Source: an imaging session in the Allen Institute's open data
# One picture, different neurons: small eye movements change which cells fire in mouse visual cortex

A neuron in this mouse's primary visual cortex fired on 133 of 153 showings of a photograph. On another 126 showings of the same photograph it never fired. The mouse was running in both cases. What differed was its eye, which had turned by roughly four degrees.

This was one of the sharpest cases, but most of the picture-driven cells around it also answered a picture several times more often at one eye position than at the other. In the most dependable responses, gaze accounted for about half of the apparent unreliability, probably because it shifts the picture on the retina. Two cells stood apart by answering their picture wherever the eye pointed. Another fired almost only in the blank intervals between pictures.

## The circuit and the experiment

The 72 cells are excitatory neurons of layer 2/3, lying 175 µm deep in a patch about 0.4 mm across. This layer combines input from layer 4 with local inhibition and feedback, and sends the result to higher visual areas. The cells made the calcium indicator GCaMP6f and were imaged 31 times a second. A "burst" here is a clear, abrupt rise in a cell's calcium, probably several spikes. Isolated spikes would mostly be missed.

The mouse, a four-month-old female, was head-fixed on a running disc. For an hour, one of eight photographs flashed for 250 ms every 750 ms. Each picture repeated many times before changing, and a lick just after the change earned water. She knew these pictures from 11 earlier sessions, but this was the first in which some flashes (201 of 4,800) were left out. Five minutes of grey screen came before and after the task, followed by ten showings of a 30-second film.

She ran during 71% of flashes and performed poorly. She cut short 338 of 650 trials by licking too early, yet licked for only 16% of changes, against 11% of sham changes in which the picture stayed the same. In her best 11 minutes she caught 27 of 36, while licking at about a quarter of comparable unchanged flashes. This is therefore the cortex of an active animal that only briefly did her task well. All measurements come from this one session.

## A few cells answer each flash

On an average flash, 1.4 of the 72 cells burst. Five cells produced 40% of all bursts in the task. Two thirds of the cells (48) distinguished between pictures, but only 30 of these answered any picture on at least one flash in twenty, and 19 of the 30 did so for a single picture. These 30 cells and their effective pictures make 43 cell–picture pairs, which are used below.

This little activity carried a good deal of information. The bursts from a single flash identified the picture 70% of the time, where guessing gives about 13%.

Such sparseness is well known. A small number of strongly responding cells can carry a natural image (Yoshida and Ohki, Nature Communications, 2020), and in this task familiar pictures recruit fewer excitatory cells than new ones (Garrett and colleagues, eLife, 2020). The usual explanation is that strong inhibition keeps a cell below threshold unless the image closely matches its inputs.

## A small turn of the eye switches cells on and off

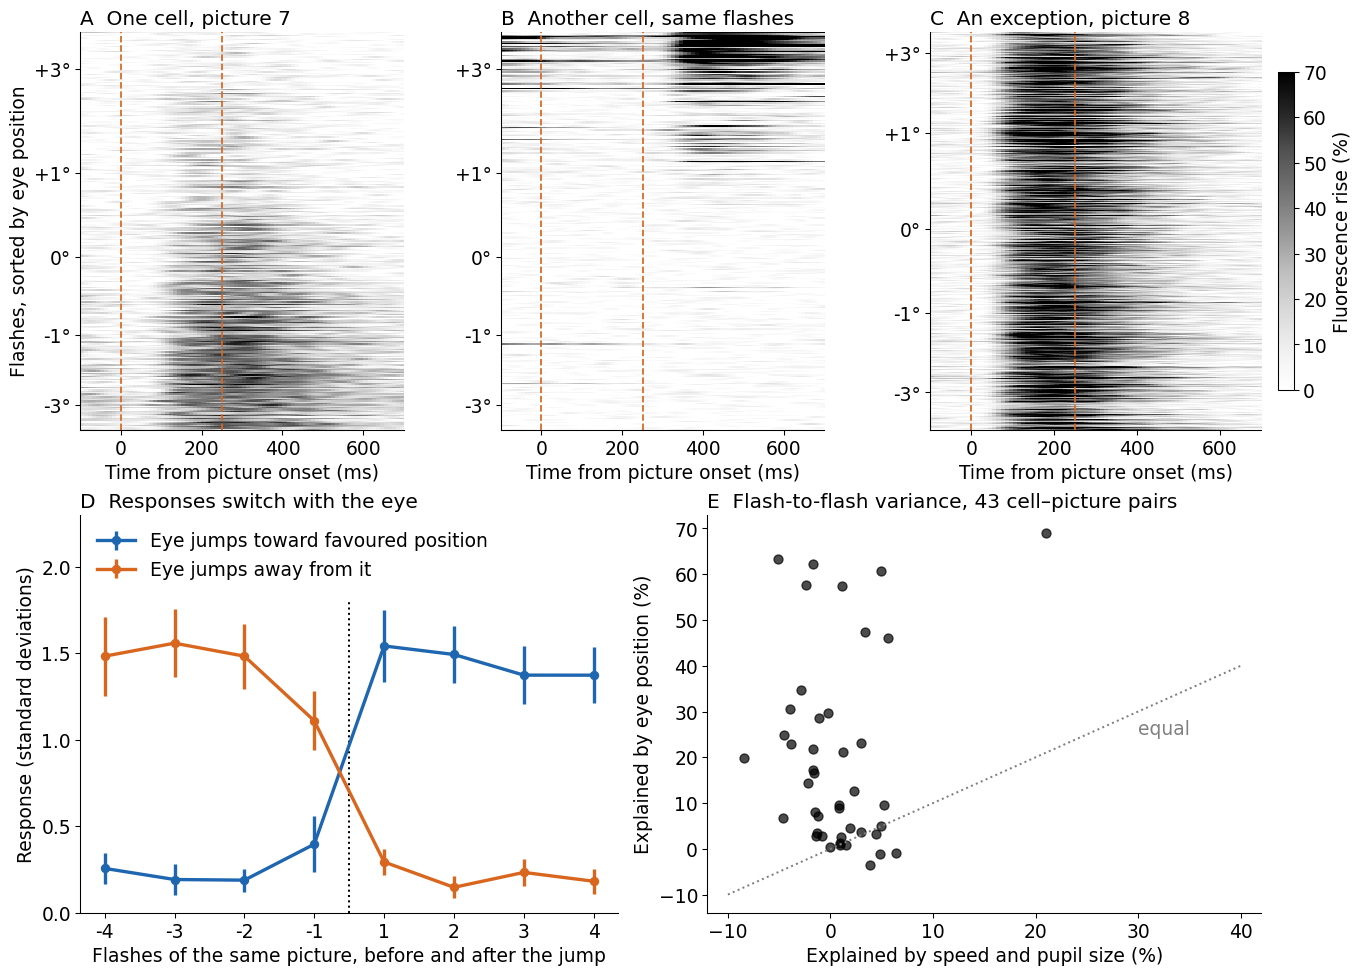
The eye moved mainly sideways, holding still and then jumping. It made 278 jumps in the hour, with a median size of about 4° and a median interval of 6 seconds, and spent 90% of its time within a 7° range. These angles are estimated from the size of the eye and may be too small.

Panels A and B show two cells during the same flashes, with dashed lines marking the picture's start and end. With the eye to one side during running, the first burst on 94% of flashes and the second on none. With the eye about 4° to the other side, they burst on 15% and 64%. Eye position mattered, beyond shuffled controls, in 37 of the 43 cell–picture pairs. In the eight most affected, the response climbed from a fifth to four fifths of its maximum over a median of about 2°.

The switch was immediate (panel D). When the eye jumped during a series of identical pictures, cells took up their new response on the very next flash and kept it. They moved in the direction predicted from the rest of the session for 40 of 44 such jumps. Slow drift cannot do this, and a brief jolt from the movement would not last.

During running, eye position predicted a median of 13% of the flash-to-flash variance in held-out trials, against 1% for speed and pupil size together (panel E). Among the ten most dependable pairs, eye position predicted 52%, speed and pupil 2%, time in the session 4% and movement of the brain nothing. In the tissue surrounding those cells, eye position predicted only 7%.

The likely mechanism is simple. A cell responds to a particular arrangement of light and dark on its patch of retina. Turning the eye slides an edge into or out of that arrangement, and the spike threshold sharpens a graded change of input into a switch.

The alternative is a signal about eye position that turns each cell up or down whatever it sees. The patch did not rise and fall as a whole, since 22 pairs favoured one side and 15 the other. More tellingly, of eight cells with clear gaze effects for more than one picture, three favoured opposite sides for different pictures, which such a signal cannot explain. One went from 92% to 46% of flashes for one picture, while the same turn of the eye took it from 4% to 40% for another. The other five kept to one side, which fits either account.

## The population's picture code depends on gaze, with two exceptions

Together these switches changed which cells stood for a picture. The pattern of responses across cells and pictures repeated closely when the eye was on the same side (correlation 0.93), and much less when it was on the other (0.47). A readout that had learned the pictures at one eye position named 84% of flashes correctly there and 53% at the other. One that had learned both positions reached about 80% without being told where the eye pointed. Given the picture, the cells' activity even revealed the eye's position (correlation 0.67).

Gaze also made cells appear to interact. Some cells that shared a picture seemed to take turns, as if inhibiting each other. In the 22 clearest cases their correlation averaged −0.25, but only −0.05 once eye position was allowed for. The 15 strongest positive correlations fell from 0.40 to 0.23, so those cells share something besides gaze. A recent preprint goes further for the foveal visual cortex of marmosets, attributing most response variability to the tiny eye movements made during fixation (bioRxiv, 2026, PMC13738441).

The two most dependable cells largely escaped all this. One answered its picture on 99% of flashes with the eye to one side and 96% with it to the other (panel C above). The second managed 79% and 95%. They may pool inputs across positions, as classical complex cells do. Or they may happen to face a long horizontal contour, which a sideways shift leaves unchanged. The pictures themselves were not available to settle this. In either case, a downstream area could get a steadier signal from such cells than from their neighbours.

## Cells fire at their own moments in the flash cycle

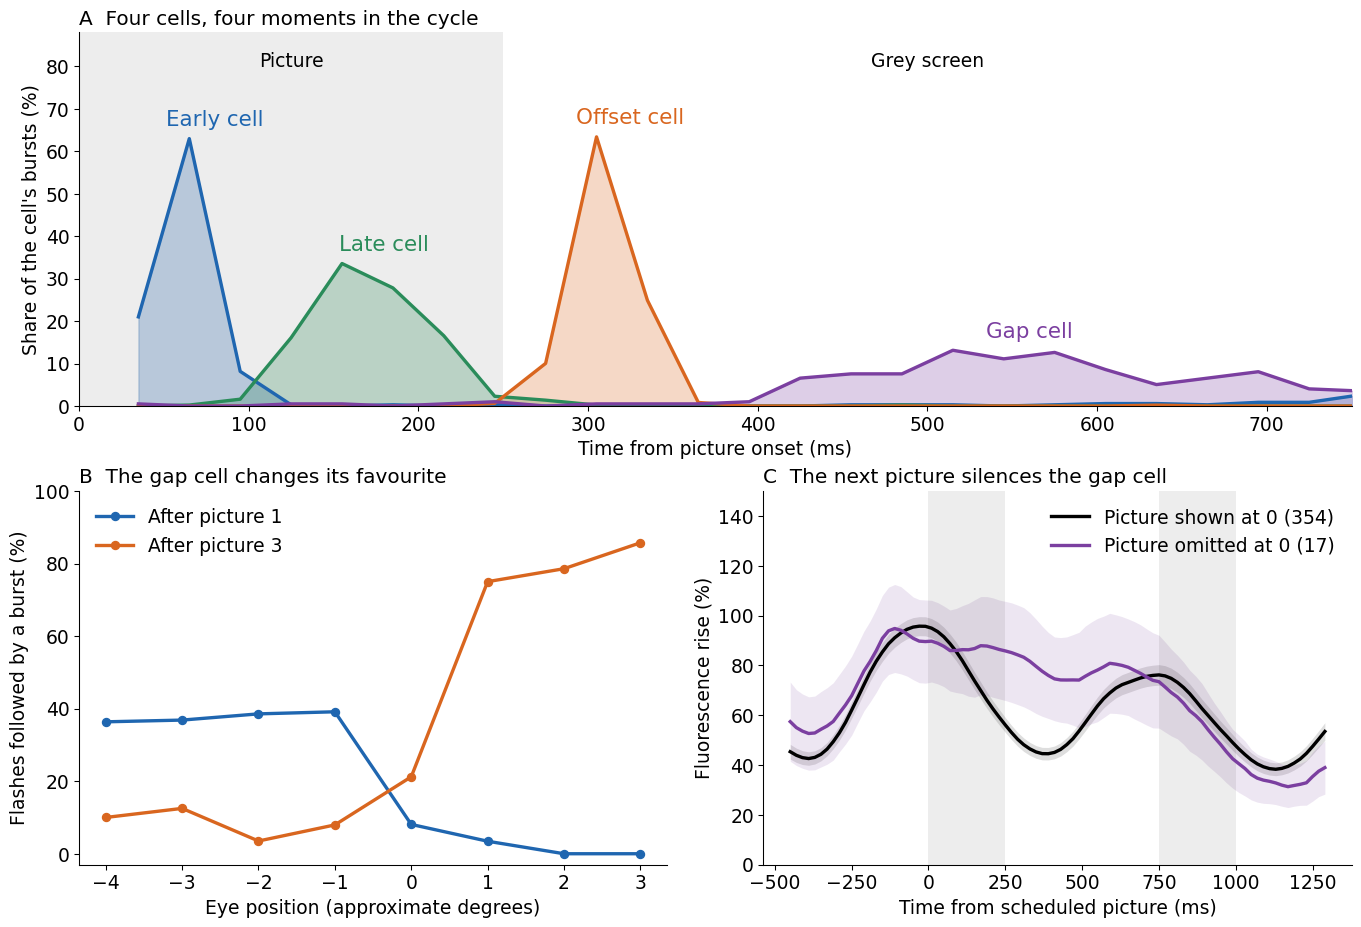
The 30 picture-driven cells did not fire together (panel A). Five began their bursts early, at a median of 54 to 76 ms after the picture appeared. Nineteen began later, between about 115 and 275 ms. Five fired roughly 60 to 150 ms after the picture had gone, and one fired later still. Most of the cells that represented a picture thus joined well after the first volley, perhaps because they needed to sum their input for longer or needed excitation from their neighbours.

The cells that fired after the picture were probably answering its disappearance. The strongest of them burst on 84% of flashes of one picture, 61 ms after it ended. A strong early cell burst 62 ms after its own picture began. In both, the middle half of the bursts fell within about 20 ms, close to the limit of the measurement. A third cell did both things, firing 59 ms after one picture appeared and 59 ms after a different one vanished.

The matching delays suggest that onset and offset use the same fast pathway. When a dark patch returns to grey, the retina sees a brightening, just as it does when a light patch appears. A long, precise delay from onset cannot be strictly excluded, because every flash lasted the same time.

## One cell fires in the gaps and is silenced by the next picture

The most unusual cell placed 89% of its bursts in the later part of the grey interval, typically about 300 ms after the picture had gone. Yet grey alone did little for it. It burst 1.2 times a minute on the long grey screens and 7.7 times a minute in the task, a difference that shrank to between three- and fourfold with running matched. Nine tenths of its active intervals followed just three of the eight pictures, so its firing on a blank screen reported what had recently been there.

That report depended on the eye (panel B). On one side, picture 1 was followed by a burst 39% of the time and picture 3 only 5%. On the other side the figures were 1% and 79%.

The next flash cut the activity short, and the cell's fluorescence halved within about 350 ms. When that flash was omitted, the signal faded more slowly, keeping on average two thirds or more of its height over the same period (panel C). The cell evidently went on firing on some of these occasions, although only 17 omissions caught it strongly active.

Firing that builds before each flash can look like anticipation. The dependence on picture and gaze suggests instead a kind of afterimage. A plausible guess is that certain patterns inhibit this cell or adapt its inputs, and that it rebounds until the next picture inhibits it again. No other cell was convincingly suppressed by the pictures, although inhibition of an already silent cell would be invisible here.

The population as a whole ignored the omissions, even though the mouse had never met one before. Cells burst about 0.5 times a minute during a missing flash, the same as late in an ordinary gap, and the first 20 omissions were no different. No cell responded reliably. The two nearest candidates each fired at scattered moments in about a dozen omissions, where their rate in ordinary gaps would give three or four. This fits earlier work in which activity that ramps through omissions is prominent in VIP inhibitory cells, while ramping is rare in excitatory cells (Garrett and colleagues, 2020).

## Running strengthens firing while the picture is on

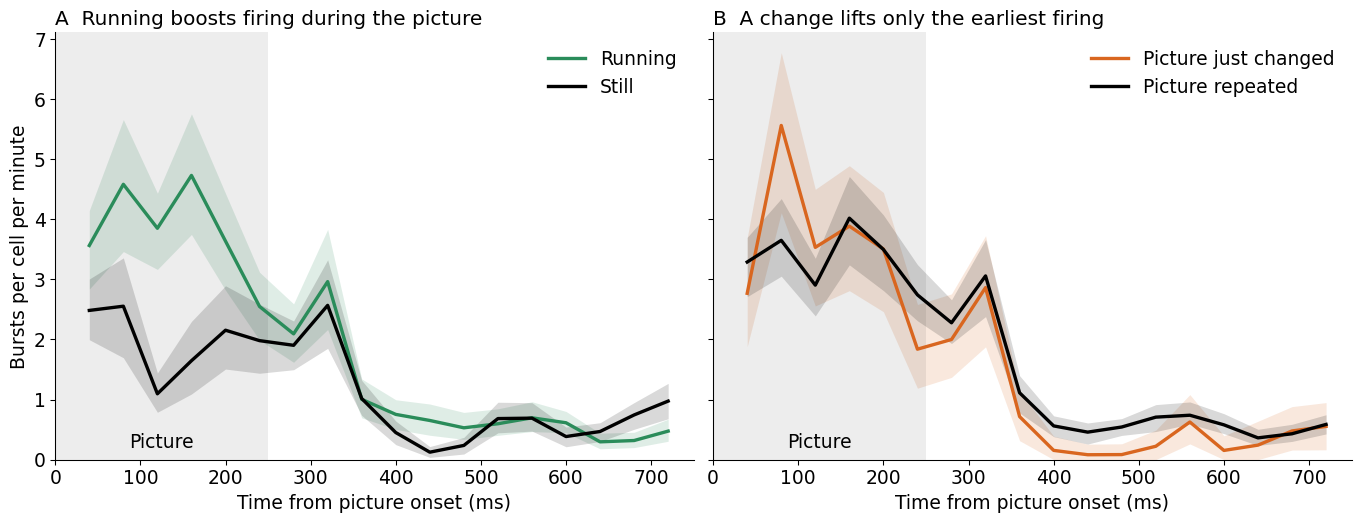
Speed mattered little once the mouse was moving, but whether she moved at all mattered considerably (panel A; bands are 95% intervals). For the same picture and eye position, cells burst 1.5 times as often during running as at rest. The gain was 1.6-fold in the first 100 ms and 2.2-fold over the rest of the picture. It was slight at picture offset (1.2-fold) and absent overall in the gap, although the gap cell itself more than doubled its rate. Single flashes identified the picture 79% of the time during running and 47% at rest.

Rest came in a few long spells, but fatigue does not explain the gain, which was similar early and late in the hour. Nor does arousal, as far as the pupil reveals it. In the resting mouse a wide pupil brought no clear rise in firing, and cells still burst 1.6 times as often during running as during rest with an equally wide pupil.

The gain was also uneven. Ten of the eleven busiest cells fired more during running, but across the whole population 21 cells rose and 11 fell. One was five times more active at rest.

Electrical recordings show that running shifts visual cortical cells from transient to sustained responses (Horrocks and colleagues, Nature Communications, 2024). The two most dependable early cells fit that account. Running raised their activity 1.6-fold in the first 100 ms and nearly threefold afterwards. The resting dip near 120 ms falls between the early cells' volley and the entry of the late cells, and running filled it mainly by recruiting the latter. A wave of inhibition that running weakens could produce both effects. The fit is imperfect, since early in the session the population gained as much in the first 100 ms as later.

## A change of picture adds little

The event that earned water barely stood out in total firing (panel B). With picture, gaze and running matched, a changed picture evoked about as many bursts as a well-repeated one (0.92 times). Only the first 100 ms showed an excess, of about 20% in the number of bursts and about 50% once their size is counted. The two most dependable early cells gave responses about 40% larger, as did a few later cells, but the population then fell below its usual rate. On the second flash of the new picture, bursts were 24% fewer than on later repeats, and on the third and fourth they were still 12 to 15% fewer.

The early excess is what rested synapses would produce after a spell without their preferred picture. The dip lasts about three seconds, which is long for inhibition recruited by a single volley. Some cells may instead need several repeats to build up their response, which is a guess.

While the mouse ran, her misses did not reflect a loss of picture information in these cells. Their bursts identified the new picture on 79% of the changes she ignored and 74% of those she licked for. If anything, the cells fired less when she licked. Those failures probably arose in motivation or in later stages of decision. However, 90 of her 225 misses came at rest, when she almost never responded and the bursts identified the picture only half the time.

## The film wakes cells that the pictures left silent

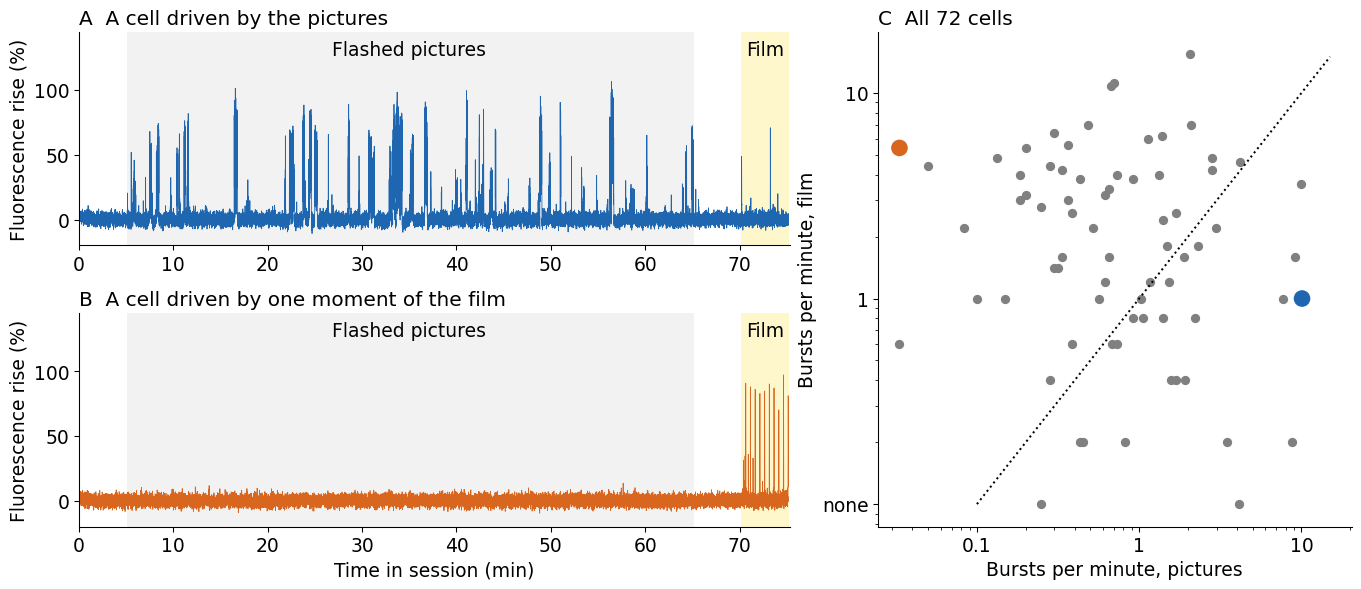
The film drove 2.8 bursts per cell per minute, although the mouse was almost always still. That compares with 1.2 for the pictures at rest and 0.8 on the grey screen just before. Forty-one cells fired at repeatable moments of the film.

The film favoured different cells. The five that supplied 40% of bursts in the task (28% at rest) supplied 4% in the film, and a cell's rate in one setting did not predict its rate in the other (rank correlation −0.14; panel C). Of 28 cells that burst less than once every two minutes in the task, 19 followed the film. One gave two small bursts in the whole hour of pictures, then fired at the same moment in all ten showings (panel B).

Gaze left its mark here too. Showings viewed from similar eye positions evoked more similar activity than those viewed from distant ones (correlation 0.47 against 0.32). The relationship held after allowing for elapsed time and pupil size.

Only about five cells responded detectably to nothing shown, and even these burst now and then. That count is a lower bound, because cells that never fire tend not to be found at all. Among the cells that were found, most silence during the task probably meant that the right stimulus had not arrived. The film offers motion and many more patterns than eight photographs. It also came last and was probably less familiar. This session cannot separate those differences.

## What this patch of cortex does

These cells mostly appear to report a particular pattern at a particular place on the retina, each at its own delay. The picture and the direction of gaze together select which cells can fire, and running sets how strongly they do. A change of picture strengthens the first volley, but neither changes nor omissions add to the total firing.

This leaves the mouse with a problem. While she ran with her eye steady, 62% of the cells that burst on one flash burst again on the next. After a jump of the eye only 27% did, and after a real change of picture 9%. Her own eye movements thus mimic much of the event she must detect.

Later circuits could discount those movements, or lean on cells that tolerate them. They could also simply pool the different cells that stand for one picture at different eye positions. Such pooling identified the six pictures that lacked a dependable, gaze-tolerant cell on 77% of flashes during running. Which solution the brain uses is not visible from this layer.

